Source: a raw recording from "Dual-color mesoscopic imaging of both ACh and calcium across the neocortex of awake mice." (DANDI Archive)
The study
The authors image acetylcholine (ACh) and calcium together across the dorsal neocortex of awake, head-fixed mice on a wheel, to ask how ACh release varies over space and time and relates to behavioural state and cortical activity.

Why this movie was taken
It is one excerpt of many sessions (spontaneous, drifting gratings or air puffs), not chosen for what it shows. Adult C57BL/6J mouse grabAM05, given neonatal viral injections of both sensors, is imaged through the intact skull. Left: ACh3.0 (extracellular ACh). Right: simultaneous jRCaMP1b (neuronal calcium). Both show haemodynamically corrected dF/F, brighter is higher, with separate grey scales (ACh -0.6 to +1.5%; calcium -1.3 to +3.3%). Both hemispheres, anterior up; midline and surroundings masked black. A 200 ms air puff hits the back fur at 14.9-15.1 s. No locomotion bout was scored; wheel speed is near zero, with slight movement after about 45 s. Pupil area varies: small at about 6-15 s and 36-48 s, larger from 48 s and largest in the last 3 s. The clip runs 0-59.7 s, 200 frames of 0.3 s (three averaged), spatially smoothed; single cells are not resolved. Spatial scale not recorded.

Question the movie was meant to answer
Do ACh and calcium signals change around the puff or with behavioural state, when and where, and do the two match?

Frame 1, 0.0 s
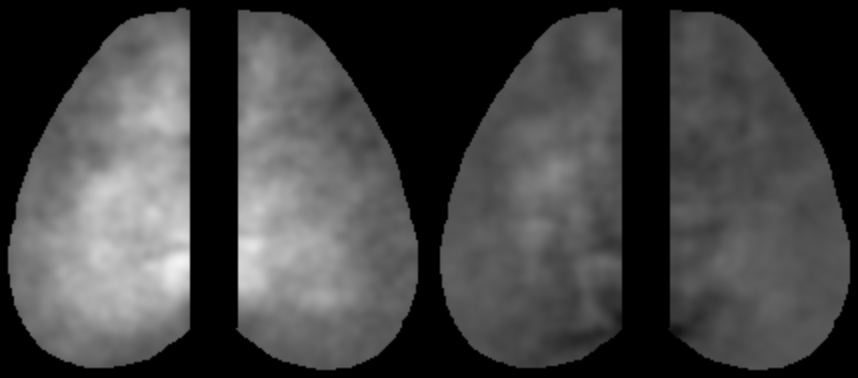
The dorsal neocortex of an awake, stationary mouse receives acetylcholine (ACh) from axons that arise mainly in the basal forebrain. In other work these neurons fire more during arousal, movement and salient stimuli, and the ACh they release acts on muscarinic and nicotinic receptors to change how readily cortical neurons respond. ACh3.0, a sensor built on a muscarinic receptor, reports transmitter outside cells, while jRCaMP1b reports calcium entering active neurons, pooled here over many cell bodies and processes. An air puff to the back at about 15 s will test whether a brief, arousing touch drives both, and spontaneous pupil changes offer a second test without running.

At the start, cortical ACh is already above baseline and unevenly distributed: it is highest in posteromedial cortex, probably retrosplenial and adjoining parietal areas, extends into medial frontal cortex, and falls off laterally and at the posterior edge. Both hemispheres share this pattern, somewhat more strongly in the left-hand one. Neuronal calcium is near baseline almost everywhere, with only a weak patch, probably sensorimotor, in that hemisphere. High ACh is therefore not matched by equally widespread calcium activity at this moment. The ACh may be left from earlier arousal, which one frame cannot establish.

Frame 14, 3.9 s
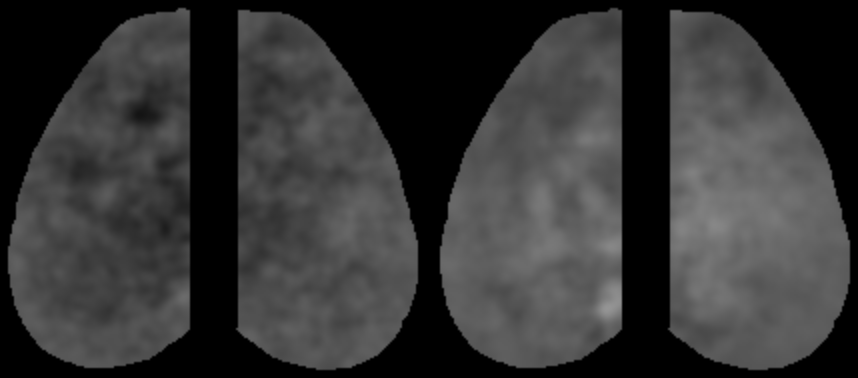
Cortical ACh collapses and then rises again within about a second and a half, so release comes in brief events rather than as a lasting high-ACh state. ACh3.0 keeps most of its elevation at 0.3 s, loses it by 0.6 s and falls below baseline by 0.9–1.2 s, most deeply in medial cortex of both hemispheres. Acetylcholinesterase clears free ACh quickly once axons fire less, but the fall below baseline may also include residual blood signal, especially near the midline vessels.

At 1.5 s the two systems rise together in one step: ACh regains its starting level, spread from medial frontal to parietal cortex, and neurons across both hemispheres become active, most in posteromedial cortex (about 1.3–1.6%) and least in frontal cortex. ACh has mostly gone by 1.8 s, while calcium stays high for that frame and subsides by about 2.4 s. By 3.9 s ACh is slightly below baseline and calcium is again mildly raised. A shared fluctuation in internal state could explain the joint rise, since no puff has come and the mouse is not running. The different durations show that the coupling is loose, and medial posterior calcium also flickers on its own.

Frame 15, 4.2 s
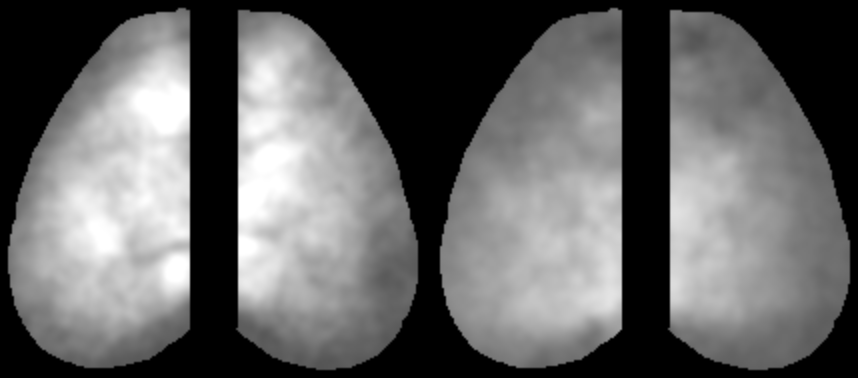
Cholinergic axons across the dorsal cortex release ACh in a near-synchronous burst, with no puff or running to trigger it. Within one 0.3 s step, ACh3.0 climbs from slightly below baseline to near or beyond the top of its scale in medial frontal, parietal and probably retrosplenial cortex of both hemispheres, while lateral and posterior margins rise much less. So fast and bilateral a rise suggests that many basal forebrain neurons fired together, probably in a brief spontaneous arousal or a small body movement that the wheel does not register. Blood-volume changes are usually slower, though the dark line crossing posteromedial cortex is probably a vessel.

Neurons join in, but with a different map: calcium rises moderately, mostly in posteromedial and parietal cortex, and least in frontal cortex, where ACh is very high. ACh therefore does not simply mirror local activity. The medial pattern resembles the first frame, supporting the idea that release comes in brief, recurring events.

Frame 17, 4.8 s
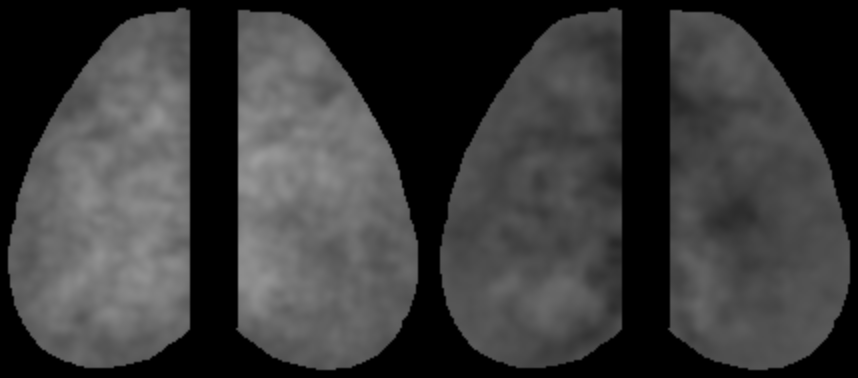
The burst fades over about half a second, with neurons falling quiet before acetylcholine has cleared. By 4.5 s ACh3.0 has lost roughly half of its peak, and by 4.8 s it is still about 0.2% above baseline across both hemispheres, with the medial peaks flattened. This stepwise decline is what acetylcholinesterase clearance and sensor unbinding should give once cholinergic axons have fallen quiet, so it fits real release.

Neuronal calcium falls faster and further: two thirds of its peak is gone by 4.5 s, and by 4.8 s it is below baseline over most of the cortex, most along the midline and in a parietal patch of the right-hand hemisphere. Cortical activity has thus ended while some ACh signal remains, from leftover transmitter or slow unbinding from the sensor.

The calcium drop is somewhat quick for this indicator, whose half-decay after a visual stimulus is about 0.5 s in other mouse cortex (PMC4846379). Inhibition after the burst could pull activity below its average, but movement or a blood-correction error may also sharpen the fall.

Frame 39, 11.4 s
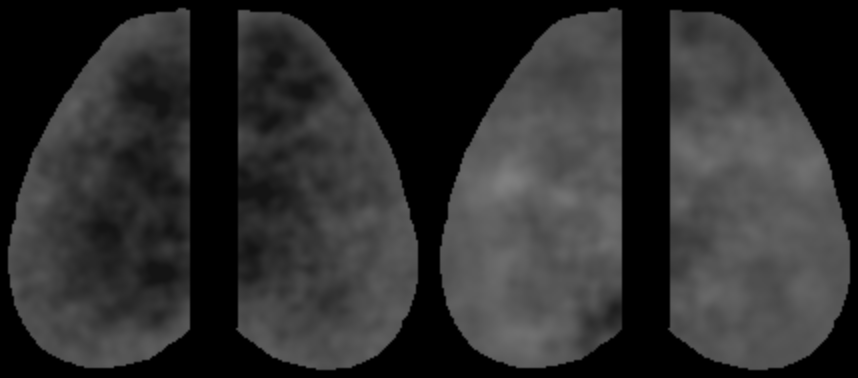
Cortical ACh swings around a low level, with one clear event shared with neurons. Neuronal activity bottoms out first: calcium is well below baseline over most of the cortex at 5.4 s, while ACh3.0 reaches its own trough at about 6.0 s, deepest in medial and parietal cortex. A small rise in both follows at 7.2–7.5 s and fades by 8.1 s.

Neurons then start the next event. At 9.0 s calcium is already about 1% above baseline in retrosplenial and left parietal cortex, when ACh has barely moved. By 9.3 s ACh is high in medial and parietal cortex of both hemispheres, with frontal calcium still weak, much as at 4.2 s. Calcium falls below baseline by 9.6 s, whereas ACh takes until 10.2 s, so activity both starts and ends ahead of the ACh signal. A common drive reaching posterior cortex first, or slower sensor kinetics, could explain the lag.

The event came while the pupil was small, which weakens the arousal explanation; a twitch or a passing cortical fluctuation is also possible. ACh sinks again by 11.4 s, again medially, while calcium stays near baseline with a faint lateral patch, probably somatosensory. Reduced release fits the small pupil, but blood absorbing light could deepen such troughs.

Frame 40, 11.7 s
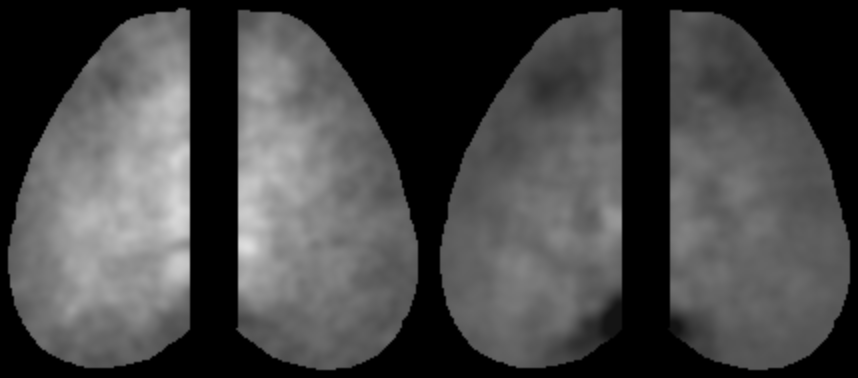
Cholinergic axons probably release ACh in another brief, bilateral burst, this time with only a weak neuronal response so far. In a single 0.3 s step, ACh3.0 swings from below baseline to clearly above it, highest along the midline from medial frontal to parietal and probably retrosplenial cortex, and lower laterally and at the posterior edge. No puff has arrived and the pupil is still small, so strong arousal is an unlikely trigger.

Neuronal calcium rises only to about 0.3–0.5% in parietal and retrosplenial cortex, far less than at 4.2 s, and stays near baseline elsewhere. It is below baseline in a frontal patch of each hemisphere, probably motor cortex, and drops further at the posteromedial corner on both sides, where large veins could contribute.

Here the ACh signal rises ahead of any widespread cortical activation, the reverse of the 9.0 s order. That mismatch argues against simple crosstalk between channels, but movement or imperfect blood correction could still affect the two sensors differently.

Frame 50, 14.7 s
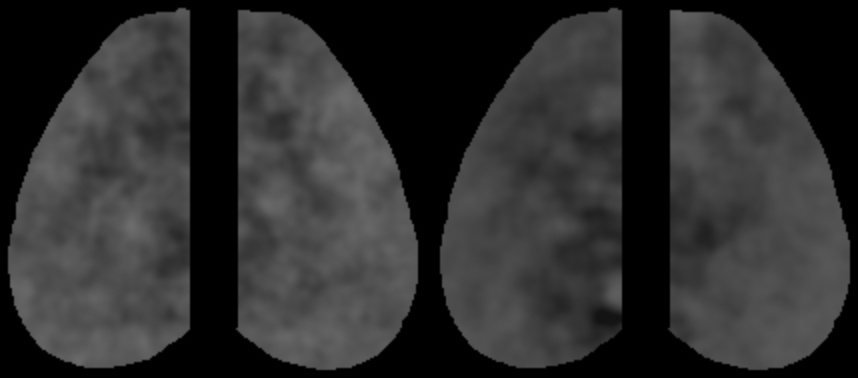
Neurons join the burst one step late, and the cortex then settles to a quiet baseline before the puff. ACh3.0 peaks at 12.0 s, still highest in medial and left parietal cortex, and only now does calcium rise to about 0.8% in left parietal cortex, with a weaker medial rise. The earlier mismatch was therefore partly one of timing, although the response stays small and left-sided. ACh is still raised at 12.3 s, mainly in posterior and medial cortex, and then stays around or slightly below baseline, lowest in medial frontal cortex, as expected once cholinergic axons quieten and acetylcholinesterase clears their transmitter. No deep medial trough follows, so the deep dips after earlier bursts are not obligatory.

The posteromedial calcium dip fades after about a second. Calcium is otherwise near baseline until it falls over most of the cortex at 14.4–14.7 s, by about 0.4%, most in medial frontal cortex and then along the posterior midline. Widespread quieting of neurons could explain this, as could a residual blood or correction error. With ACh low and the pupil small, the cortex probably meets the puff in a low-arousal state.

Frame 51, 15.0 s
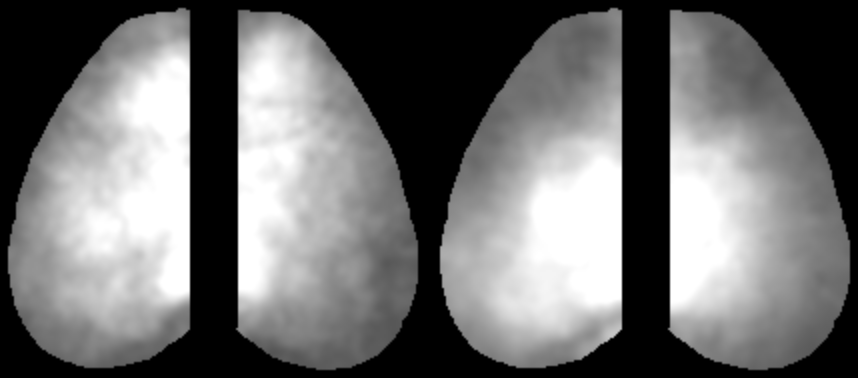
The puff drives cortical neurons and cholinergic axons together, within one 0.3 s step of its arrival. Neuronal calcium jumps from below baseline past the top of its scale in posteromedial cortex of both hemispheres, probably retrosplenial, parietal and the neighbouring trunk somatosensory area, which would receive touch from the back. It rises less laterally and in frontal cortex, where it reaches only about a quarter of the posteromedial level.

ACh3.0 also reaches its ceiling, but along the whole medial strip, so that medial frontal cortex is nearly as high as retrosplenial cortex, and it extends into left parietal cortex. Release this broad suggests that the puff excites many basal forebrain neurons, rather than ACh following local activity. The differing maps also argue against simple crosstalk.

Both maps closely resemble the 4.2 s event, so part of this response may be general arousal or a startle movement; in other mice, sound-evoked ACh release in prefrontal cortex is largely explained by arousal and movement (PMC13251989). Movement artefact remains possible. The frame interval is too coarse to show which signal led, and saturation hides the true peaks.

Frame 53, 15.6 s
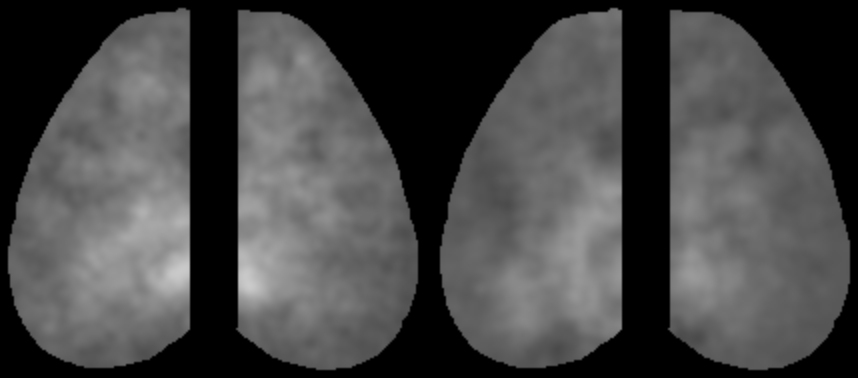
The cortical response to the puff is over within about half a second. At 15.3 s, after the air has stopped, neuronal calcium is still near its ceiling in left posteromedial cortex but has fallen from about 3% to 2.3% on the right; the initial response was more symmetrical. ACh3.0 likewise stays highest in left parietal and medial cortex. By 15.6 s neurons are weakly active, in a retrosplenial and parietal remnant below 1%, and are near baseline in left lateral cortex.

ACh remains modestly raised across both hemispheres, most in retrosplenial cortex on both sides. The last ACh and the last calcium thus lie in the same place, where the neuronal response was also strongest, so lingering local drive or simply a larger starting signal could account for it as well as slower clearance by acetylcholinesterase.

Calcium loses three quarters of its signal between 15.3 and 15.6 s, faster than the roughly 0.5 s half-decay measured for this indicator elsewhere (PMC4846379). A startle movement or incompletely corrected blood inflow therefore probably sharpens the response, although its timing still ties it to the puff.

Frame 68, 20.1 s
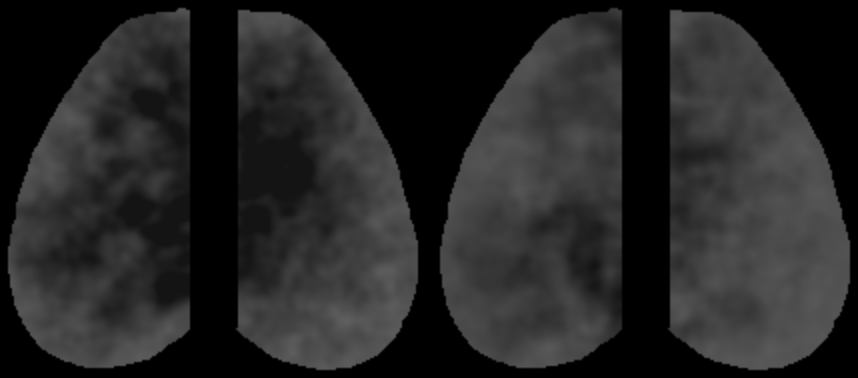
The puff leaves the mouse more aroused, yet cholinergic tone swings rather than staying high. The pupil averages more than twice its pre-puff area over these seconds (about 80% of the session median, from 31%), while ACh3.0 falls below baseline by 16.2–16.5 s, recovers to slightly above it from 17.1 s, and rises clearly in medial frontal and parietal cortex of both hemispheres at 18.0 s. That rise fades over nearly a second. A second bout of basal forebrain firing, perhaps from lingering arousal, could explain it, but one trial cannot tie it to the puff.

Neurons stay mildly active meanwhile: calcium is about 0.2% above baseline over much of the cortex from 16.5 to 17.7 s, most in posterior and retrosplenial areas. At 18.0 s only retrosplenial and posterior cortex join the ACh rise, and at 18.6 s a weak frontal patch, so ACh is again raised without matching widespread activity.

Both systems then sink. By 20.1 s ACh reaches the scale floor along the medial cortex, and calcium is below baseline over most of it, most in left posteromedial cortex. Reduced release and quieter neurons fit, but with the pupil still large, incompletely corrected blood inflow is a serious alternative.

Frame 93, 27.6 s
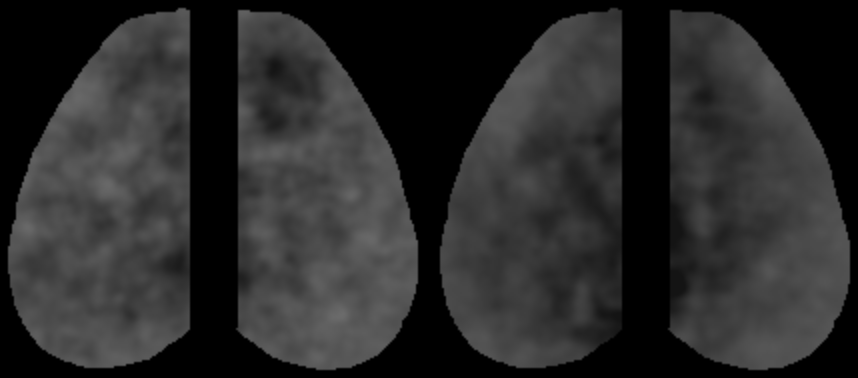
Small, separate pulses of acetylcholine recur every two to three seconds, while neurons are mostly less active than average. From its 20.1 s trough ACh3.0 rises above baseline at 21.0–21.6 s in medial frontal and parietal cortex, again at 24.3–24.6 s, most in medial cortex (about 0.5–0.6%), and weakly at 26.7 s in parietal and retrosplenial but not frontal cortex. Between these it returns to or slightly below baseline, lowest in medial frontal cortex. Basal forebrain axons probably fire in brief bouts, with acetylcholinesterase clearing each release before the next.

Neurons join only weakly: calcium climbs to about baseline at 21.3 s, slightly above it at 24.3–24.6 s, most in retrosplenial cortex, and not at all at 26.7 s. In between it falls about 0.5–0.6% below baseline, deepest along the posterior midline at 25.5 s and broadly again at 27.3–27.6 s.

At 25.5 s ACh is near baseline where calcium is deeply low. Haemoglobin absorbs the green sensor's light more strongly, so simple blood inflow should darken ACh3.0 at least as much; quieter neurons or a correction error confined to the calcium channel fit better.

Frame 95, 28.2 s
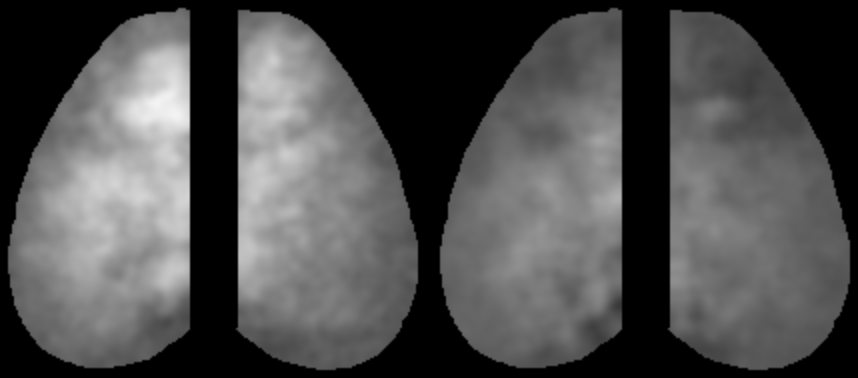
Neurons recover first and acetylcholine follows, in a larger spontaneous event about 13 s after the puff. By 27.9 s, neuronal calcium has climbed from well below baseline to about baseline in medial and parietal cortex, slightly above it on the left, while frontal calcium is still low. ACh3.0 stays near baseline and even dips in left medial frontal cortex. By 28.2 s ACh has surged across both hemispheres, approaching its ceiling in that same frontal area and running high through left parietal and medial cortex. Calcium climbs in step, to about 1% in left medial and parietal cortex and half that on the right, while most of frontal cortex stays near baseline.

A shared brainstem or thalamic drive could activate cortex just before basal forebrain axons release ACh, as the 9.0 s order also suggested, but slower sensor kinetics could also explain the one-frame lag. The frontal swing from dip to peak in 0.3 s keeps a movement artefact possible. Release again reaches medial frontal cortex, where neurons respond least.

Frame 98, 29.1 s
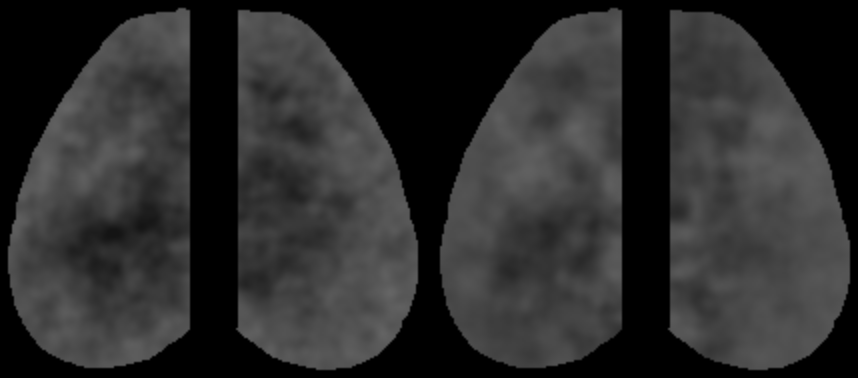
Cholinergic axons probably fall quiet again, ending the event within a second. ACh3.0 falls in steps: by 28.5 s it has lost about half its rise and is highest in left medial cortex, and by 28.8 s it is only slightly above baseline. The time course repeats that of the 4.2 s burst and again fits acetylcholinesterase clearance and sensor unbinding.

Neurons stay active in left parietal and medial cortex at 28.5 s, while the right hemisphere is already near baseline. By 28.8 s calcium is slightly below baseline over most of the cortex, with dips beside the posterior midline on both sides. Activity thus ends while some ACh signal remains, as at 4.8 s.

By 29.1 s ACh drops below baseline in left parietal and bilateral medial cortex, sparing the lateral margins. Calcium also dips in left parietal cortex, overlapping the deepest ACh trough. Reduced tonic release with local quieting could explain this, but a shared trough after a shared rise also fits incompletely corrected blood inflow.

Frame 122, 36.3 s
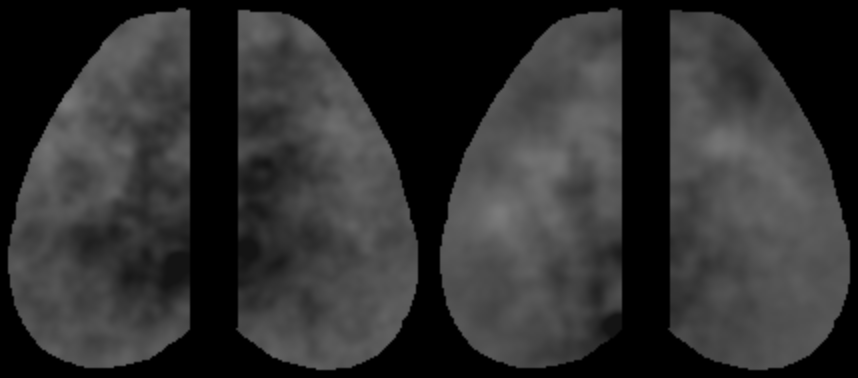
A joint event interrupts a spell of low cholinergic tone and low activity. After a medial trough at 29.4–30.3 s, ACh3.0 rises in one step at 30.6 s across both hemispheres, most in medial cortex (about 0.6%), and stays raised for nearly a second. Neurons rise with it at 30.6 s in medial parietal and retrosplenial cortex on both sides, while frontal cortex is below baseline. By 31.2 s calcium has faded and is low in left posterior cortex, although ACh is still high. Repeated or prolonged axon firing could hold ACh up after activity ends, as could slow clearance.

Tone is low again by 31.8 s and recovers to around baseline, with a small broad ACh rise at 34.2–34.5 s that neurons do not share. At 35.1 s ACh bottoms out in medial frontal and retrosplenial cortex, and at 36.3 s it is lowest in retrosplenial cortex on both sides, with frontal ACh partly recovered. Calcium is below baseline for most of this time, returning almost to it by 36.3 s with faint patches, probably somatosensory.

Falling basal forebrain firing fits a shrinking pupil, although slow vessel-diameter oscillations near the midline could also contribute.

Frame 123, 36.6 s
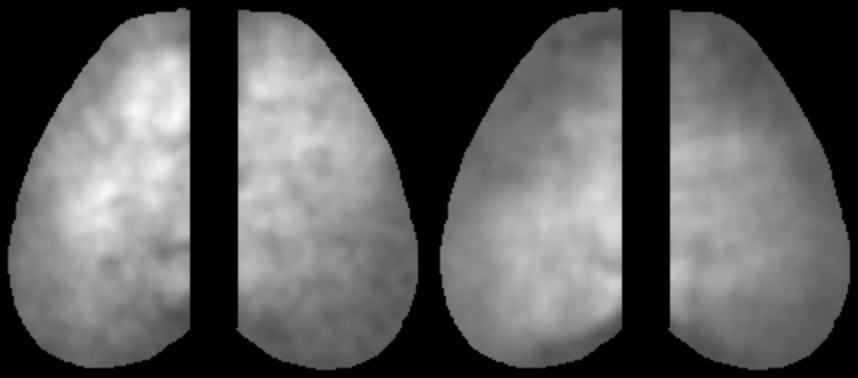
Cholinergic axons across both hemispheres break the quiet spell with another near-synchronous burst, and this time neurons join strongly. Within 0.3 s, ACh3.0 swings from its medial trough to near its ceiling in left medial frontal and parietal cortex. It rises less on the right and least toward the lateral and posterior margins. Neuronal calcium climbs most in medial parietal and retrosplenial cortex, to about 1.8% on the left and 1.4% on the right, and reaches about 0.5% in frontal cortex. The two maps overlap in parietal cortex but part at the ends: ACh extends forward and calcium backward, much as at 4.2 s and at the puff, without a puff.

The pupil is small and the wheel still, so a large arousal is not an obvious trigger. A brief twitch is a good candidate: resting mice often make whisker twitches shorter than 0.5 s (PMC10238096), and ACh rises sharply after facial twitches (PMC13251989). A spontaneous drive reaching both basal forebrain and cortex is also possible, and a movement artefact could add to such a fast joint jump. Slow vessel oscillations, suggested for the preceding trough, cannot alone explain so rapid a reversal.

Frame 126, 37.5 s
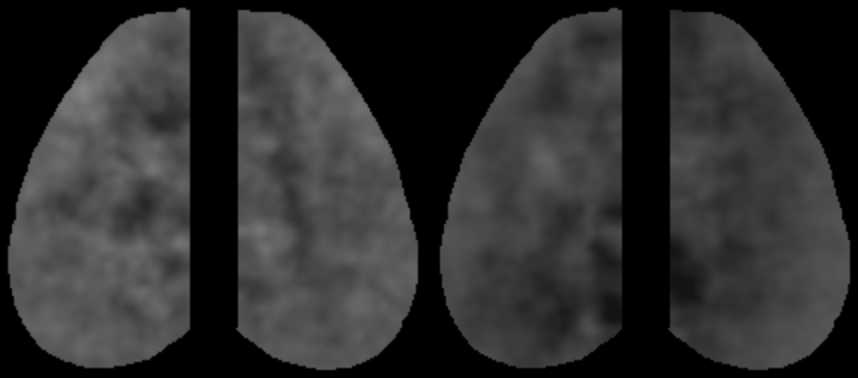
Neurons fall silent first and acetylcholine clears after them, ending the joint event within a second. At 36.9 s both remain raised: ACh3.0 has lost the top of its frontal and parietal peaks but is still high across both hemispheres, and calcium persists at about 1% in left parietal and posterior cortex and along the right midline, while frontal calcium is already at baseline. By 37.2 s calcium is below baseline over most of the cortex, while ACh is still moderately raised; ACh reaches baseline only by 37.5 s. This stepwise ACh decline fits acetylcholinesterase clearance and sensor unbinding, as at 28.5 s. Calcium's drop through baseline in one 0.3 s step is faster than jRCaMP1b usually decays, so an artefact may sharpen it.

Each signal then dips largely where it had risen: ACh in left medial frontal and parietal cortex, calcium in retrosplenial cortex on both sides and left posterior cortex. Reduced release and post-activity inhibition could explain these different maps. Delayed blood inflow alone fits less well, but remains possible near the midline.

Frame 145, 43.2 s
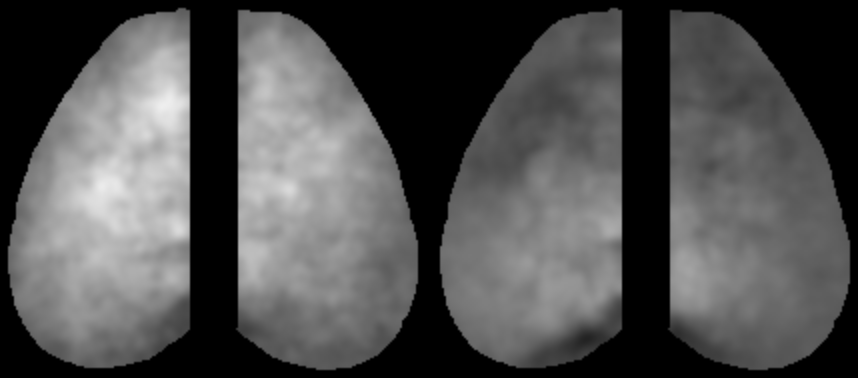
Three joint events follow about two seconds apart while the pupil is small. ACh3.0 is low to begin with: at 38.4 s it nears its floor in medial cortex, yet calcium is slightly above baseline, so neurons can be active when cholinergic tone is probably low. Blood could deepen the ACh trough, because haemoglobin absorbs the green sensor's light more than the red one's.

Neurons lead the first event. Calcium peaks at 39.3 s over frontal, medial and parietal cortex, ACh peaks one step later at 39.6 s, and by 39.9 s calcium is below baseline while ACh is still raised. Calcium then falls deeply and broadly at 40.2–40.5 s. At 41.1 s both rise again, calcium along the medial posterior cortex and ACh in medial and parietal cortex; by 41.4 s ACh is gone and anterolateral frontal neurons are briefly active. At 42.3 s ACh rises in frontal and sensorimotor cortex on both sides, more on the right, with little calcium change. By 43.2 s ACh is high across both hemispheres, peaking medially, while calcium rises mainly in parietal and retrosplenial cortex.

These recurring events suggest a common drive reaching basal forebrain and posterior cortex, perhaps twitches. The sharp posteromedial dips at 42.3 and 43.2 s are probably venous blood or movement rather than silenced neurons.

